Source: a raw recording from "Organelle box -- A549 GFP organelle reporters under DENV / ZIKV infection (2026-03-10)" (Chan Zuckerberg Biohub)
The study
Live A549 human lung adenocarcinoma cells, each well carrying one GFP-tagged organelle marker, were imaged in 3D every 6 h on a spinning-disk confocal under four conditions: two uninfected replicate wells, Dengue virus and Zika virus.

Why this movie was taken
It is one field of uninfected control well B4, one of 31 uninfected fields with this marker (wells A4 and B4), collected for comparison with the infected wells C4 (Dengue) and D4 (Zika). It was not chosen for any event. Left: GFP-tagged SLC3A2, a plasma membrane marker, as a maximum projection that may not span the cells' whole depth (gamma 0.7, fixed contrast; brightest parts can saturate). Right: label-free phase reconstructed from brightfield, one plane, so the panels need not show the same depth. 0.353 µm per pixel. Only 4 frames, at 0, 6, 12 and 18 h after the first; filming began a few hours after virus was added to the infected wells. No virus was added here. Cells can move, divide or detach unseen between frames. Bleaching, drift and focus are uncorrected.

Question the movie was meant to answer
Without virus, do cell number, shape, cell contacts and the SLC3A2 signal change over 18 h, and if so how?

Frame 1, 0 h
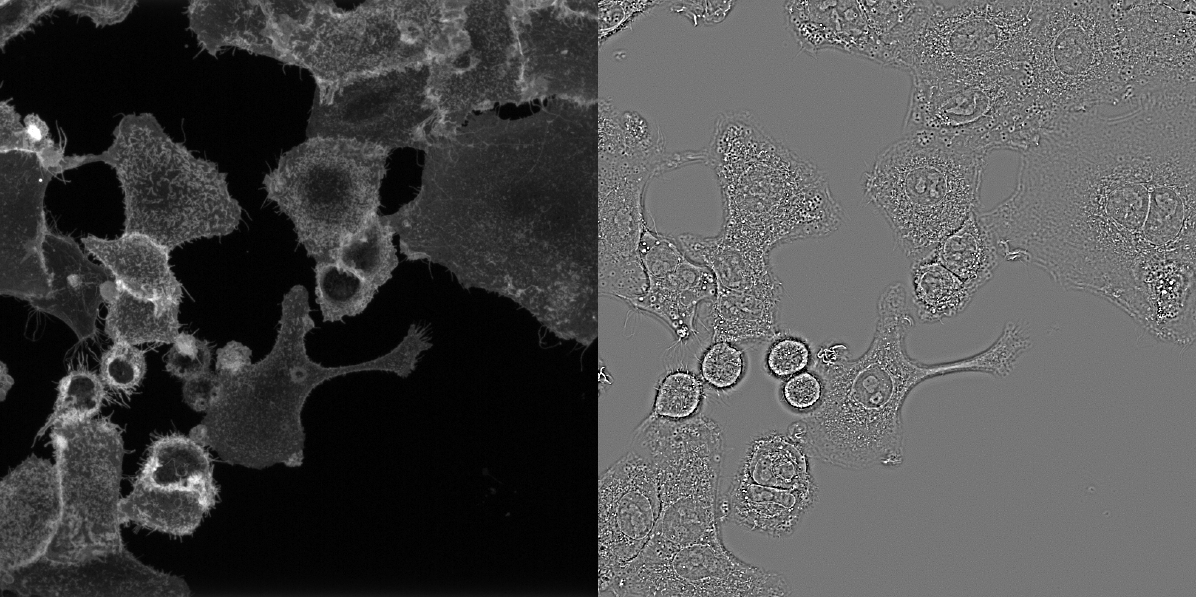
These A549 cells are lung carcinoma epithelial cells that divide, crawl and gather into islands. Their GFP-tagged SLC3A2 (CD98hc) is a single-pass membrane glycoprotein. In other work it carries light chains such as LAT1 to the surface, forming amino acid exchangers, and binds β1 integrins, linking nutrient uptake to adhesion and growth. This control well asks how much the cells and their marker change over 18 h without virus, so that viral effects can be told apart.

The culture is sub-confluent, with islands beside bare substrate into which cells can spread. SLC3A2 outlines whole cells and fills short ridges and spikes, probably microvilli, plus filopodia or retraction fibres at edges. It is brighter at several contacts, where two membranes meet or overlap. The very broad cell with two adjacent nuclei, possibly binucleate, is dimmer, as is the cell extending a long, fan-tipped process; lower expression or fewer membrane folds could explain this. Four rounded cells lie between islands, two of them touching and similar in size, perhaps recent daughters, though weak attachment is also possible. Their dark centres fit membrane around an unlabelled interior, with the cell tops probably outside the projection. A compact pair below shares a bright interface, perhaps also after division.

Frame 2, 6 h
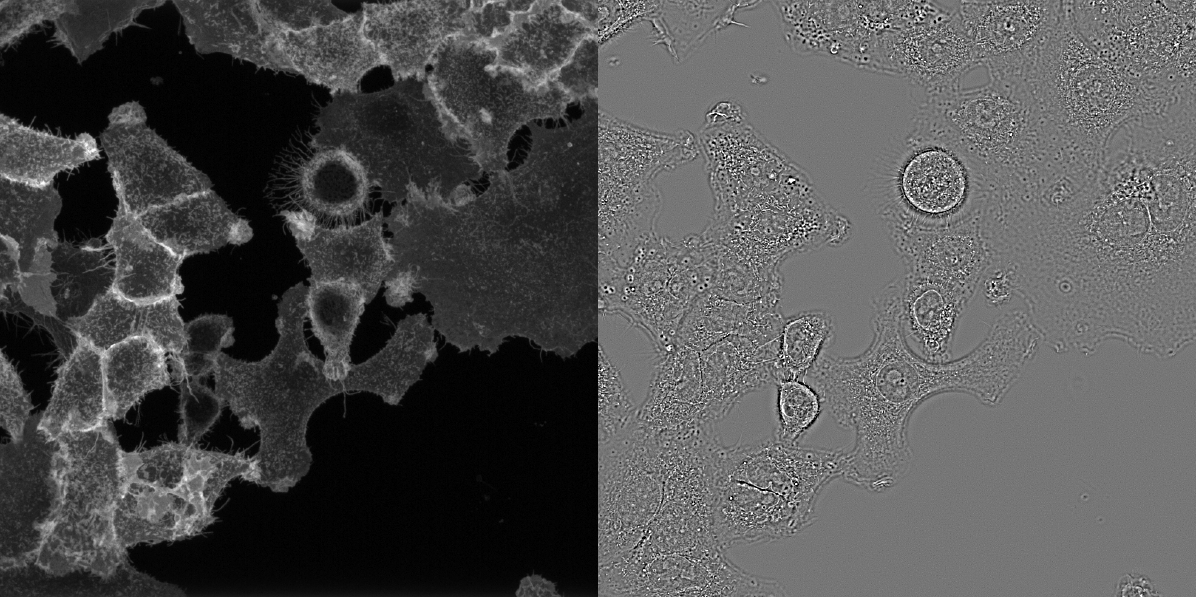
The control cells are spreading, joining neighbours and apparently still dividing; SLC3A2-covered area grows from about 56% to 65% of the field. Two of the four rounded cells have probably become the flat, spiky pair now joined to the left-hand island, while the dimmer touching pair is only partly flattened. Respreading weakens the poor-attachment explanation, and the matched dimness of that second pair fits sister cells. The compact pair below has flattened too.

The large cell at the top of this island is now two similar cells sharing an SLC3A2-bright border within much the same outline, so it probably divided unseen; in other cells, daughters respread along retraction fibres into the mother's footprint (PMC7614879). Across the gap, a previously spread cell has rounded to about 22 µm, ringed by radial fibres. This looks like mitotic rounding, but chromosomes are not labelled and detaching interphase cells can round similarly (PMC10165398).

The long-process cell has broadened its thin arm into a wide sheet, probably by actin-driven protrusion, and its edge now just touches the very broad cell. In the left island a smooth SLC3A2 patch lies over the margin of a dim, vesicle-rich cell, and its signal is close to the sum of the two neighbours. Membranes probably overlap there, so brighter contacts need not mean more protein.

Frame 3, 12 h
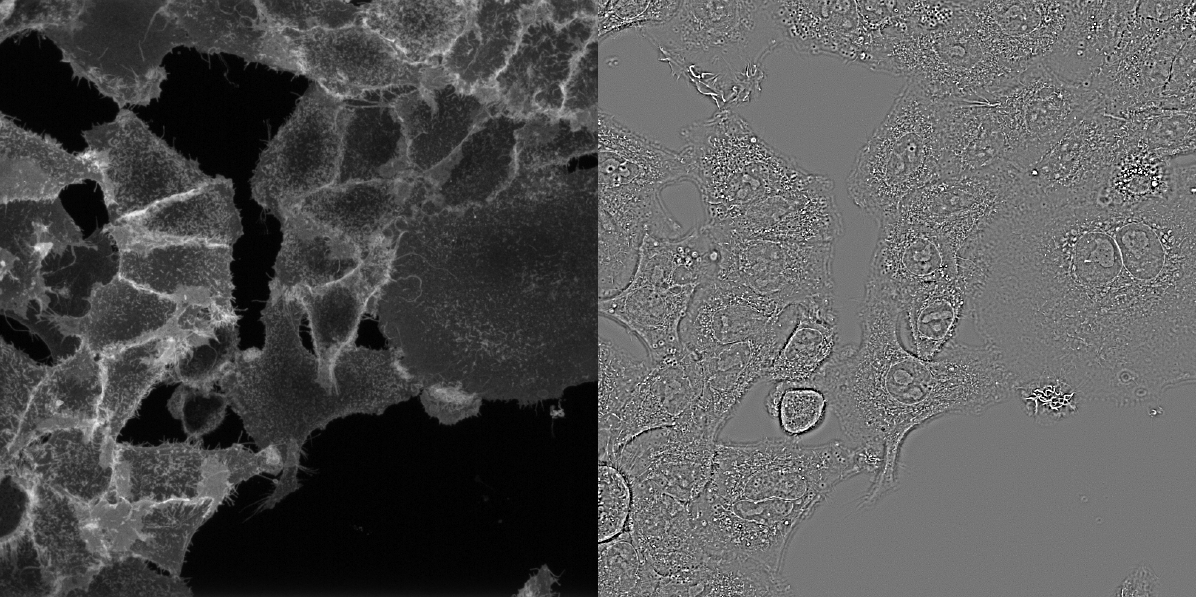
The control cells are still closing their gaps, covering about 75% of the field, and are probably still multiplying. The rounded cell and its radial fibres are gone, and flat cells fill its place. Two with similar, dense SLC3A2-positive spikes are probably its daughters, which fits the mitotic reading, although the split went unseen and six hours of movement makes lineage uncertain. Another cell, cut by the field boundary beside the left-hand island, has rounded, perhaps entering mitosis.

The very broad cell has advanced its free front by about 17 µm, and its narrow touch with the long-process cell has become a broad contact. Its two nuclei lie side by side with no SLC3A2 border between them, strengthening the binucleate reading; failed cytokinesis or fusion could produce this. The long-process cell has reduced its lower lobe to a thin tail, probably by contracting its rear while its front adheres.

One of the dim touching pair has flattened against the left island, but the other has lost its pointed ends and become rounder than at 6 h. Its spreading has therefore stalled or reversed, which simple post-division respreading does not explain; weak adhesion is again plausible. SLC3A2 still outlines surfaces and contacts, with no obvious general loss.

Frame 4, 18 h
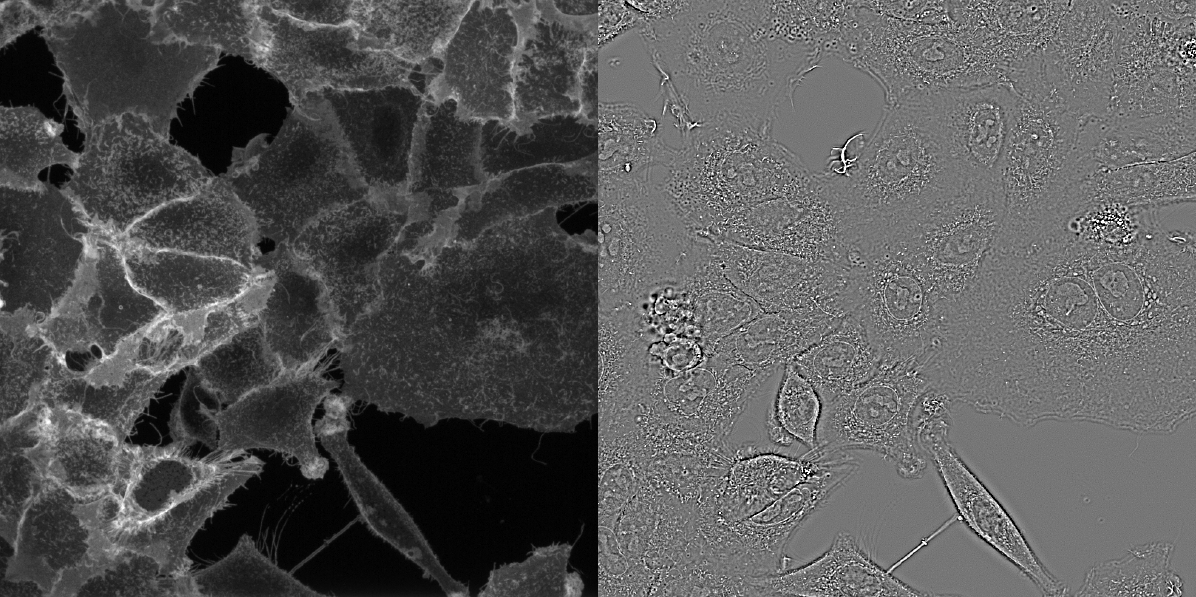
The uninfected cells have joined their islands into a nearly continuous sheet covering about 85% of the field. The channel between the left and right islands has closed except for a pinhole and a rounded opening above, probably as lamellipodia advanced from both sides. The bright contacts within the left island persist while the cells change shape, so neighbours stay together as they move. SLC3A2 shows no general loss.

The very broad cell has advanced its front by another 11 µm or so, with both nuclei still unseparated by membrane. The long-process cell's tail is gone, and it is probably the compact triangular cell nearby. A spindle-shaped cell of uncertain origin occupies bare substrate, joined to another by a thin, SLC3A2-positive thread: a stretched membrane tether or a late division bridge.

The last compact cell of the dim pair has stretched to about 25 by 12 µm but remains thick, so it has changed shape more than it has spread, and weak adhesion is not excluded. In the lower pair, flat at 12 h, one cell has thickened again, by contraction or early mitotic rounding.

Blebs and a shrunken round body lie where the dim, vesicle-rich cell of the left island was at 12 h. That cell has probably died without virus, and its neighbours' SLC3A2-positive membranes now cover most of its place.

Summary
SLC3A2 carries amino acid transporters and binds β1 integrins in other work (PMC10562705). Here it marks the surface of A549 cells that spread, probably divide and close gaps without virus. At 0 h, separate islands bordered bare substrate, with four rounded cells between them. By 6 h, two had probably flattened into the left island, a large cell there had been replaced by two with a shared border, a cell across the gap had rounded within radial retraction fibres, and the broad binucleate-looking cell had just touched the long-process cell. By 12 h, flat cells, two of them probably the rounded cell's daughters, filled that place, and the touch had become a broad contact. By 18 h, most of the channel between islands had closed, probably through lamellipodia advancing from both sides, although open areas remained elsewhere. The slow member of the dim pair rounded again by 12 h and then elongated. A dim, vesicle-rich cell in the left island was replaced by blebs at 18 h, probably one death. Divisions remain inferred, because no frame shows a cell splitting.

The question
Partly. Cell number probably rises, as the 0–6 h replacement of one large cell by two and the 6–12 h loss of a mitotic-looking cell suggest, but one probable death, entry from outside the field and uncertain lineage prevent a firm count. Shape clearly changes: rounded cells flatten, some cells thicken again, and the long process becomes a sheet, then disappears. Contacts clearly increase: covered area rises at every step, about 56, 65, 75 and 85%, and the islands join most visibly from 12 to 18 h. Three other uninfected fields, from both wells, rose similarly, from 57–59% to 79–83%. SLC3A2 stays at surfaces and contacts. Its median signal over covered area did not fall overall, but it redistributes as cells spread and overlap. Total protein was not measured, and projection depth and bleaching limit comparisons. A few fields cannot set the control range or show any viral effect.

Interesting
1. The broad cell keeps two adjacent nuclei from 0 to 18 h while its free front advances about 37 µm. It may be a stable polyploid cell from failed cytokinesis or fusion. Binucleation is likely; its origin is unknown. A DNA dye, 3D membrane imaging and faster filming would test this. Its dim SLC3A2 could reflect expression or membrane thinning; a second membrane dye would separate these.

2. Smooth, bright SLC3A2 patches without spikes lie beside contacts from 6 h on. In three sampled patches the signal matches or exceeds the sum of the two flanking cells, as stacked membranes would give. Neighbours may be sliding lamellae over each other, so gap closure may involve overlap as well as abutment. Confidence is moderate; z-sections of mixed cells carrying different membrane colours would test it.

3. The thread at 18 h has a small thickening partway along it, so it could be a late division bridge with a midbody or a tether with trapped membrane. Confidence is low, because its formation was unseen. Minute-scale imaging with tubulin and CEP55 markers would distinguish them.

